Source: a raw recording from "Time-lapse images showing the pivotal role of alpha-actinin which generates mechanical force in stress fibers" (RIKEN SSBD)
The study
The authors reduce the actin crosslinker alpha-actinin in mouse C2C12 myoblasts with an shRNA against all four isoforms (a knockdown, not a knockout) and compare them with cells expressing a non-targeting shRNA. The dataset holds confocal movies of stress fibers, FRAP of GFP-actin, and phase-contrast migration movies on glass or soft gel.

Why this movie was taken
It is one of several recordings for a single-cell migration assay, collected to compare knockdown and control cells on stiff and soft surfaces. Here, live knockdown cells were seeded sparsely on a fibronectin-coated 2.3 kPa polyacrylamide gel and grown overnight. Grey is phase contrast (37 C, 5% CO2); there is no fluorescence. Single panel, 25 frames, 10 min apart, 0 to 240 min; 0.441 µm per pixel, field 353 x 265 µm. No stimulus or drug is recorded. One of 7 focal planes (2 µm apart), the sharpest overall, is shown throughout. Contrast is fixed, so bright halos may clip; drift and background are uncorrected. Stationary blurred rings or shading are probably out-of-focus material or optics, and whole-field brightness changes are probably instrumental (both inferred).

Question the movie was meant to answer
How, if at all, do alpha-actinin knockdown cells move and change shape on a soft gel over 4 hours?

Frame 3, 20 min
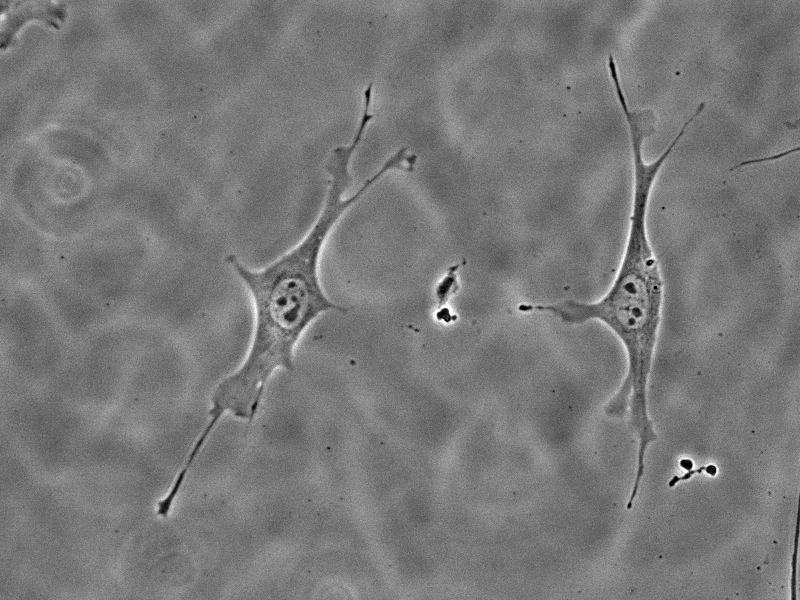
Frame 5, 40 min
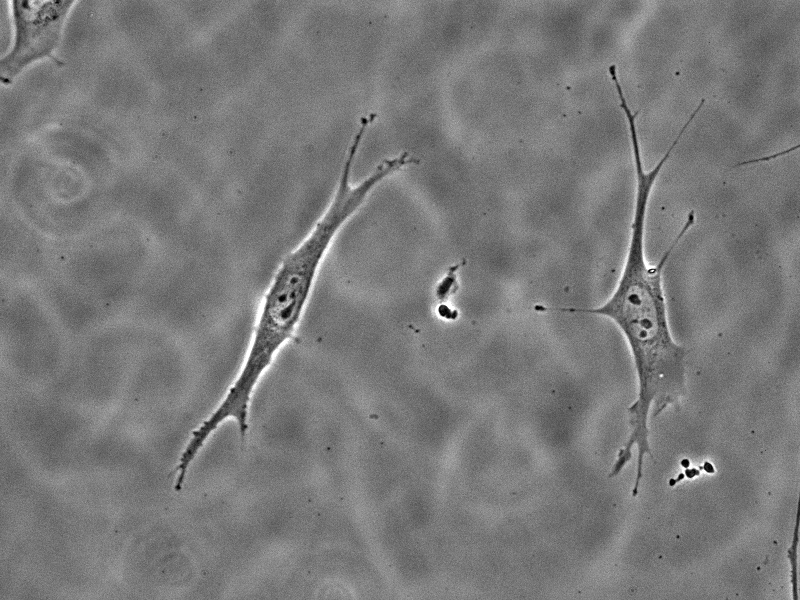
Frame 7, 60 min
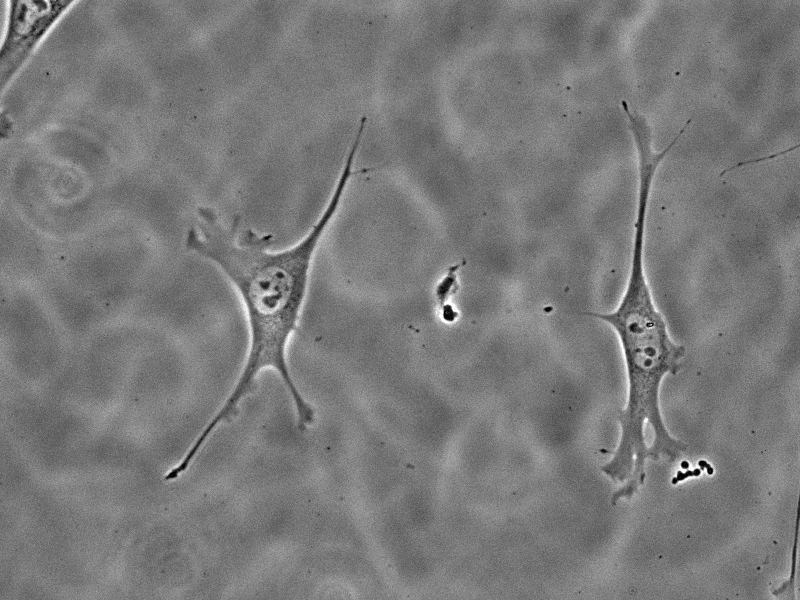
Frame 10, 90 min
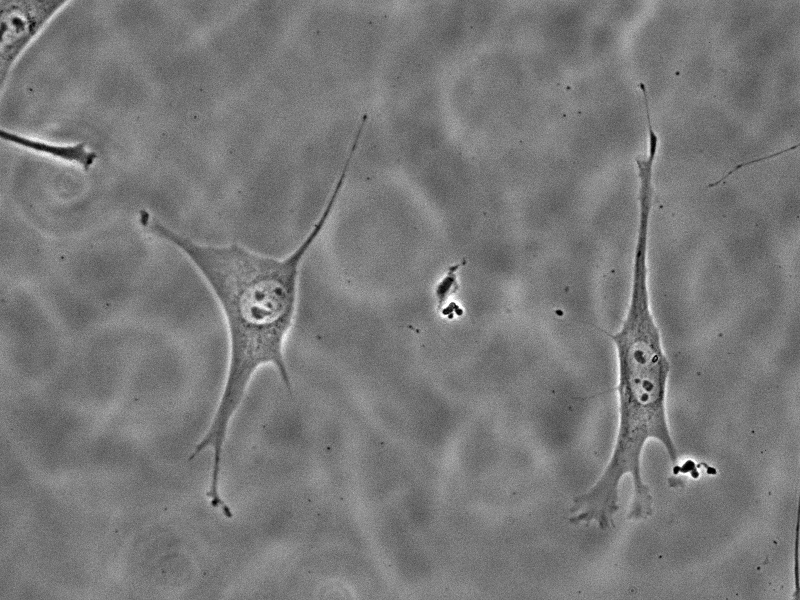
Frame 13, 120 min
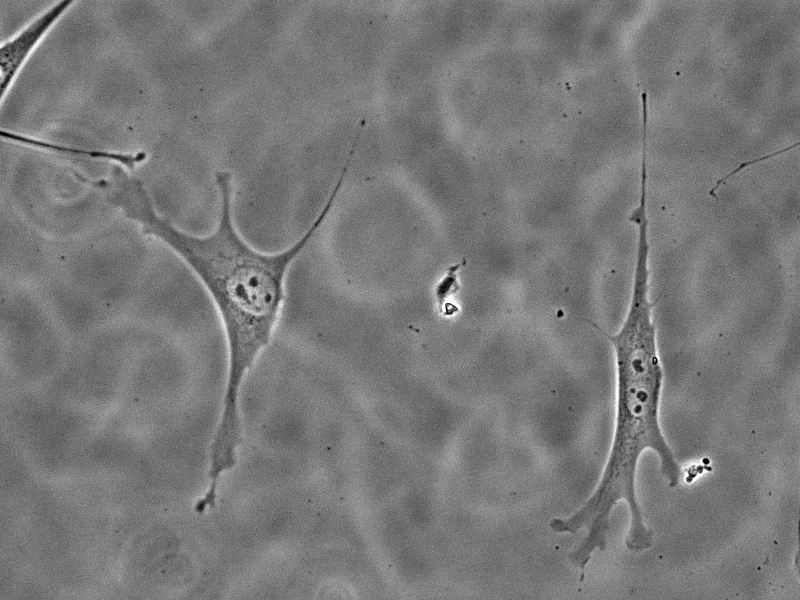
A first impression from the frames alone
Fan-like sheets seem to travel out along one process in repeated rounds, like protrusive waves. Seen: a small ruffle or fin repeatedly appears partway down the lower process, and in the next frame or two a fan sits farther out or at the tip. Rounds: 10-30, 60-80, 110-120, 150-160 and 170-190 min. Steps are about 20 µm per 10 min (my estimate, about 2 µm/min), with roughly 20-50 min between rounds. Between rounds the process narrows to a dark-tipped thread. The notes describe separate 'spreading' and 'narrowing' events, not a recurring outward pattern. Established: growth-cone-like actin waves move along neurites at a few µm/min, and fin-like protrusive waves occur on cells held in thin, near one-dimensional shapes. Inference: these myoblast processes may be excitable and send out actin waves that periodically refill the tip. Whether alpha-actinin loss matters is unknown. At 10 min sampling, fins in successive frames may not be the same structure.

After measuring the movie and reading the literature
Thin sheets move outward along a myoblast arm
In one myoblast with reduced alpha-actinin on a soft gel, thin sheets appeared progressively farther out along one long arm in 7 of 11 checked ten-minute steps, resembling known protrusive waves, though the images are too far apart to prove that any one sheet travelled.

First, what is missing. No frame pair shows one fin moving, because frames are 10 min apart and steps are about 20 um. A width-profile correlation favours outward movement in this process (0.27 against 0.04 inward, 0 of 1000 shuffles) but not in two other processes where I can see outward fins (p 0.49 and 0.88). Its window was also chosen after seeing the fins.

The fins themselves are plain, and the field does not drift. In the one process studied, 7 of 11 scored steps go outward, one goes inward and three stay or are ambiguous. I count about four rounds, starting near 10, 60, 110 and 140 min. Only rounds 2 and 3 show two outward steps in a row, about 18-26 um each. In those two the shaft thins again behind the front, as a travelling wave would leave it. In rounds 4-5 it stays broad, which fits a lamella spreading along the process; in round 1 the whole process thins at once.

The fans do not simply refill the tip. In two of four rounds the old thread pulls back while the fan makes a new tip beside it or advances over it.

Could the recording have made the pattern? Sparse sampling could: separate sheets that form and collapse in place can look ordered when seen every 10 min. Only one of seven focal planes is shown, so a sheet lifting out of focus could seem to vanish or reappear. The phase halo can widen outlines, and thin tips were lost by segmentation at 160-170 min. These could create or hide individual steps, but not the fins.

By eye, outward-ordered fins recur in 2 of 5 other movies: one of three knockdown and one of two control. Since a control shows them, nothing assigns them to alpha-actinin loss. The control steps were smaller, but one process per condition cannot support a difference.

The nearest paper opened, PMC7374753, describes ruffles resembling cyclic actin waves in elongated cells on suspended fibres, C2C12 included. PMC5372798 gives neuronal wave intervals of tens of minutes and notes fin-like structures in 3T3 cells. The source paper could not be retrieved; the record and a related review show nothing about it.

Seen: sheets, mostly outward order, old thread retracting. Untested: fin identity, actin, excitability, periodicity, alpha-actinin. Best reading, for this one process: a known kind of protrusive front in a new setting, with rounds 2 and 3 about even odds of being truly travelling.

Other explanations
1. Ordinary lamella advance over or beside a retracting thread, no travelling pulse. For: frames 16-20, broad shaft behind the front, retracting thread, and the control fin that simply became a branch. Against: thinning behind in rounds 2 and 3. About 0.3. 
2. Separate lamellipodia forming and collapsing in place, with apparent order from sparse sampling and choice of frames. For: frames 2-3 and 15-16, and null tests in other2 and other5. Against: shuffle test in the main process, two-step sequences in rounds 2 and 3. About 0.2. 
3. Caused by alpha-actinin loss: not shown. Outward fins occur in 1 of 2 control movies; the slower control steps come from one process and cannot support a rate difference. Below 0.1 (separate question from the shares above). 
4. Drift, focus or repeated frames create the fins: against, a check. Under 0.03.

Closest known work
NEAREST OPENED: PMC7374753 (passages). Elongated cells on aligned suspended fibres, C2C12 among them, show membrane ruffles resembling cyclic actin waves; a wave is shown travelling along the cell body. Same: cell line, elongated shape, travelling ruffles. Differs: suspended fibres, not a flat soft gel; no knockdown; focus on twines. Left as new: only the setting (flat, unpatterned 2.3 kPa gel) and the old thread retracting as the fan advances in 2 of 4 rounds. 
PMC5372798 (opened, passages): neuronal waves from soma to tip, mean intervals 27 min on 2 um and 91 min on 6 um stripes; notes fin-like structures in 3T3 cells on nanofibres. Differs: neurons, patterns. 
PMC4639865 (Guetta-Terrier 2015, not opened; cited): protrusive waves along nanofibres. 
PMC5741660 (not opened; abstract): waves move from neurite base to tip and transiently retract the growth cone, which resembles the tip retraction here and reduces what is new. 
PMC4167701 (not opened; abstract): local lamellipodium advance and retraction along filopodia shafts, on glass or soft polyacrylamide; resembles rival 1.

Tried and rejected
Geodesic kymograph: tip length inflated in some frames (127 against about 92 um at 150 min), not used for speed. Row-profile kymograph: automatic peak rows move outward in rounds 1-3 (407-400-427, i.e. slightly inward first; 410-437-485; 413-463), INWARD at 140-150 min (436-414), and stay put at 90-100 min (440-444, a side spur); no peak found at 160-170 min, where thin tips are lost. Correlation test: positive in main, null in other2 and other5. Dropped: five rounds (about four); 'refills the tip' for rounds 2 and 4; a faster rate in knockdown (one process each); my earlier statement that the round 1 shaft stays broad (it thins within 10-20 min, together with the whole process).

